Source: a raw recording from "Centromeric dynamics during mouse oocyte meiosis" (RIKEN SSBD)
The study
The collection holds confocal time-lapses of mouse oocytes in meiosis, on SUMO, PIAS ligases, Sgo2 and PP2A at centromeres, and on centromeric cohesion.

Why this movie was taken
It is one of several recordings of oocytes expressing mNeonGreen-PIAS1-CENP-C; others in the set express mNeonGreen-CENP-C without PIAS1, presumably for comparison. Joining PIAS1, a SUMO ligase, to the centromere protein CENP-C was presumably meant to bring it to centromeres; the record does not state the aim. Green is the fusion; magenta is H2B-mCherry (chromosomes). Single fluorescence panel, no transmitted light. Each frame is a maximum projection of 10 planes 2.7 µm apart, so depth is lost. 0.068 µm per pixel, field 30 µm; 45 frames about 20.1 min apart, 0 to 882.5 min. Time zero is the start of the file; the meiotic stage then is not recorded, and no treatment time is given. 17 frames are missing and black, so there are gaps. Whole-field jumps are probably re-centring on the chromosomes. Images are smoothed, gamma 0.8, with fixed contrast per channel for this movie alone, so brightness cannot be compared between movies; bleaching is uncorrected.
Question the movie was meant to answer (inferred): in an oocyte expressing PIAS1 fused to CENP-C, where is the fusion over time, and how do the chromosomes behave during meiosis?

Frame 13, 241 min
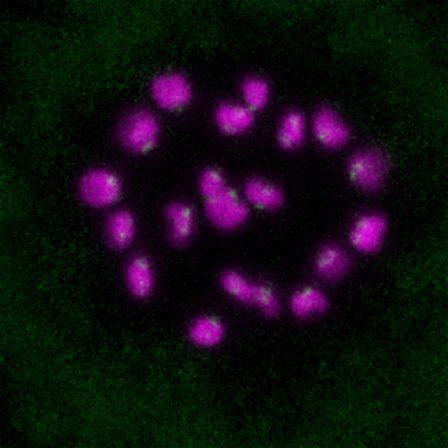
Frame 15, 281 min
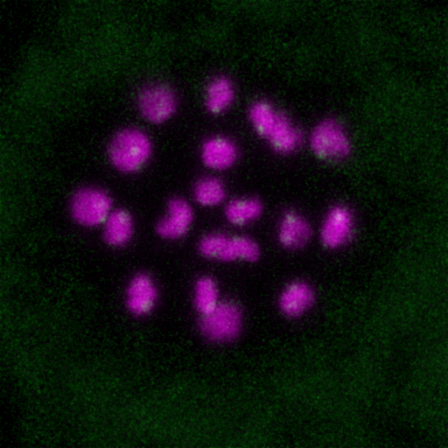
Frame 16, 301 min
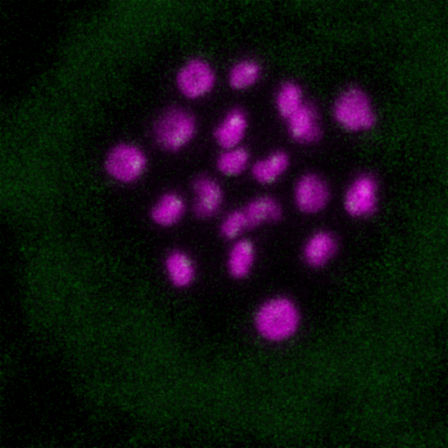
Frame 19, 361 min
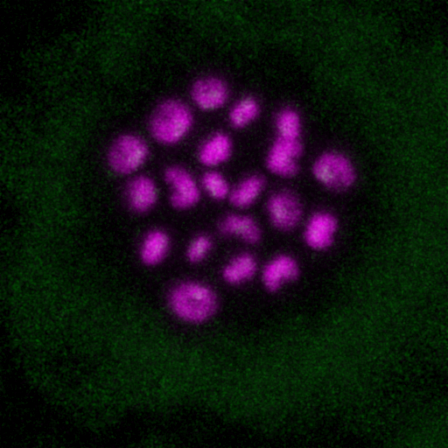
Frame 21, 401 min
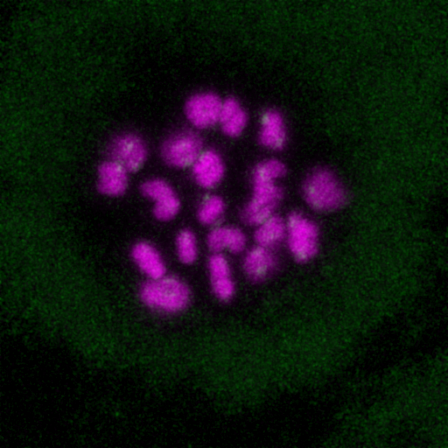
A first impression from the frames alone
The cytoplasmic 'fusion' signal behaves like a perispindle organelle shell, not a freely diffusing pool. Seen: the weak cytoplasmic signal is patchy. At 301-421 min it forms a shell around a signal-poor chromosome zone, with darker patches outside. At 501-521 min it is a band bordering the retained set, and it is nearly absent around the other chromosome set. Known: a soluble protein should enter a polar body at a similar concentration. In mouse oocytes, mitochondria gather around the meiosis I spindle and are largely kept in the egg, and flavoproteins fluoresce green. Inference: part of this signal may be mitochondrial autofluorescence, or fusion bound to mitochondria or ER. This weakens the argument that bleaching is unlikely because the cytoplasmic signal does not fall: the two signals may not be the same fluorophore.

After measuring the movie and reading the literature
Faint green shell around spindle, source unproven
In one mouse egg cell a weak green haze forms a shell around the dividing chromosomes and seems to stay mostly in the egg; similar but weaker haze appears in two of five other cells, one of them without PIAS1, and no available control tells whether it is the tagged protein or the cell's own background light.

The deciding tests are missing: no uninjected or H2B-only oocyte, no organelle marker, no FRAP. What follows separates the shape, which is seen, from its cause, which is untested.

Seen, in one oocyte: after nuclear breakdown weak green is missing from the chromosome region, and at 241-421 min it forms a shell: 0.6 inside, 16.5 at 14-15 µm, 4.7 at 19 µm at 301 min. The inner edge holds in all measurable sectors (22, 18 and 10 at 241-301 min; only 1-4 later). The outer edge holds in 8/8 and 12/12 sectors at 301 and 361 min, but 9/14 and 7/18 at 401 and 421 min. At 501-542 min it borders the retained chromosomes, while surroundings of the other masses are at display black. In MII the dark zone is gone.

Could processing have made it? In part. The plate is seen nearly end-on in frames 15-22, so a maximum projection keeps a dark column along the spindle, and black-level clipping exaggerates the edge and may hide polar-body signal. Neither makes the bright band itself.

A similar, weaker haze is visible in 2 of 5 other movies, one of them CENP-C without PIAS1, both from the same day; it is not convincing in 3 of 3 movies of the other day. So PIAS1 is not needed in one oocyte, and day or settings may matter.

The red channel copies the shell, with correlation 0.86-0.97 in 15 of 16 main frames, 0.84-0.97 in L19 and 0.80-0.96 in L1. This does not identify the emitter: bleed-through from fusion, broad autofluorescence, shared exclusion of two soluble proteins, and chromosome glow in late frames could each contribute, and the drifting slope argues against one emitter. In the main oocyte cytoplasm rises while spots fall, which fits a separate source but also release or new synthesis. Overlapping noise-based brightness in 3 same-day oocytes leans towards background, but it is a weak proxy confounded with construct. Green followed transmitted-light granularity inconsistently in three oocytes, which gives no support for mitochondria. In CENP-C L21 haze seems to enter the polar body, by eye, against the general claim of retention.

Background from organelle-rich ooplasm is thus the leading explanation at about 45%, mainly because ER-like vesicles and mitochondria are known to surround this spindle (PMC6959240; PMC11095938) and oocyte FAD autofluorescence is measurable (PMC9562116). The first reader's caution is reasonable: until the source is known, a steady cytoplasm should not be used as a bleaching control for centromere spots. The biology itself is ordinary, and the source paper was not found.

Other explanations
1. Fusion bound to or trapped among ER or mitochondria, about 20%. For: bleed-through would explain the red copy; rising haze with falling spots fits release from centromeres. Against: one oocyte without PIAS1 shows haze too, so it would have to be a property of CENP-C or of the tag. Untested.
2. Soluble fusion and soluble H2B-mCherry both depleted from the spindle region, about 20%. For: explains both channels; new translation explains the rise; in CENP-C L21 haze by eye seems to enter the polar body. Against: dark patches outside the shell and near-black surroundings of the other chromosome set.
3. Projection, clipping or optics as the main cause, about 15%, and certainly a contributor. For: the near-end-on plate in frames 15-22 puts the spindle along z, so a maximum projection keeps a dark column; the zone fills when the plate is side-on in MII; black-level clipping sharpens edges and can erase weak polar-body signal. Against: projection alone does not create the bright side of a bounded band.
Codec cross-talk between channels was not excluded. In L14, off-chromosome green blobs have R/G -0.01 to 0.44, against a cytoplasm slope of 0.49-2.3, but that slope has r of only 0.17-0.47 up to frame 31; this is weak evidence of a separate red component in that oocyte only.

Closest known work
Nearest: PMC6959240 (opened, passages): mouse MI spindle enclosed by ER-like vesicles and then a mitochondria-enriched region. Same: spindle-clear zone with an organelle shell. Differs: no green background in a centromere-reporter movie in the passages read.
PMC11095938 (opened, passages): in controls mitochondria accumulate at the MI spindle periphery and ER around the spindle. Same geometry, by organelle imaging.
PMC9562116 (opened, passages): FAD and NAD(P)H autofluorescence measured confocally in the oocyte compartment. No perispindle shell in the passages read.
PMC5566217 (not opened): Raman imaging of living mouse oocytes with a mitochondrial marker band.
Retention of mitochondria by the egg is general knowledge; no direct paper was opened. Left as new: only that such a shell can contaminate the channel of a centromere reporter, a technical caution whose source is untested.

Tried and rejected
Variance-mean calibration: curved, movie-dependent intercepts; only SNR squared kept, as a weak proxy.
Transmitted-light granularity, 3 oocytes of 180105, rough/smooth. Green: L2 1.06-1.35 in frames 15-29 but 0.81 in 31; L14 1.04-1.11; L21 0.76-0.90 up to frame 27, 1.13 in 31. Red: L14 1.16-1.29; L21 1.12-1.27 up to frame 27, 0.94 in 31; L2 0.78-0.99, the wrong way. Flipped-image nulls reached r 0.40 for green, and a middle plane was compared with a projection, so this gives no support for green on mitochondria.
Late R/G correlations (frames 33-45) are confounded by chromosome glow and shared falloff with distance.
Blob test crashed late in L14; L21 was not reached. Polar-body ratio not measurable. L21 polar body is by eye only, glow not removed. SNR output was cut off for L14 and L21.

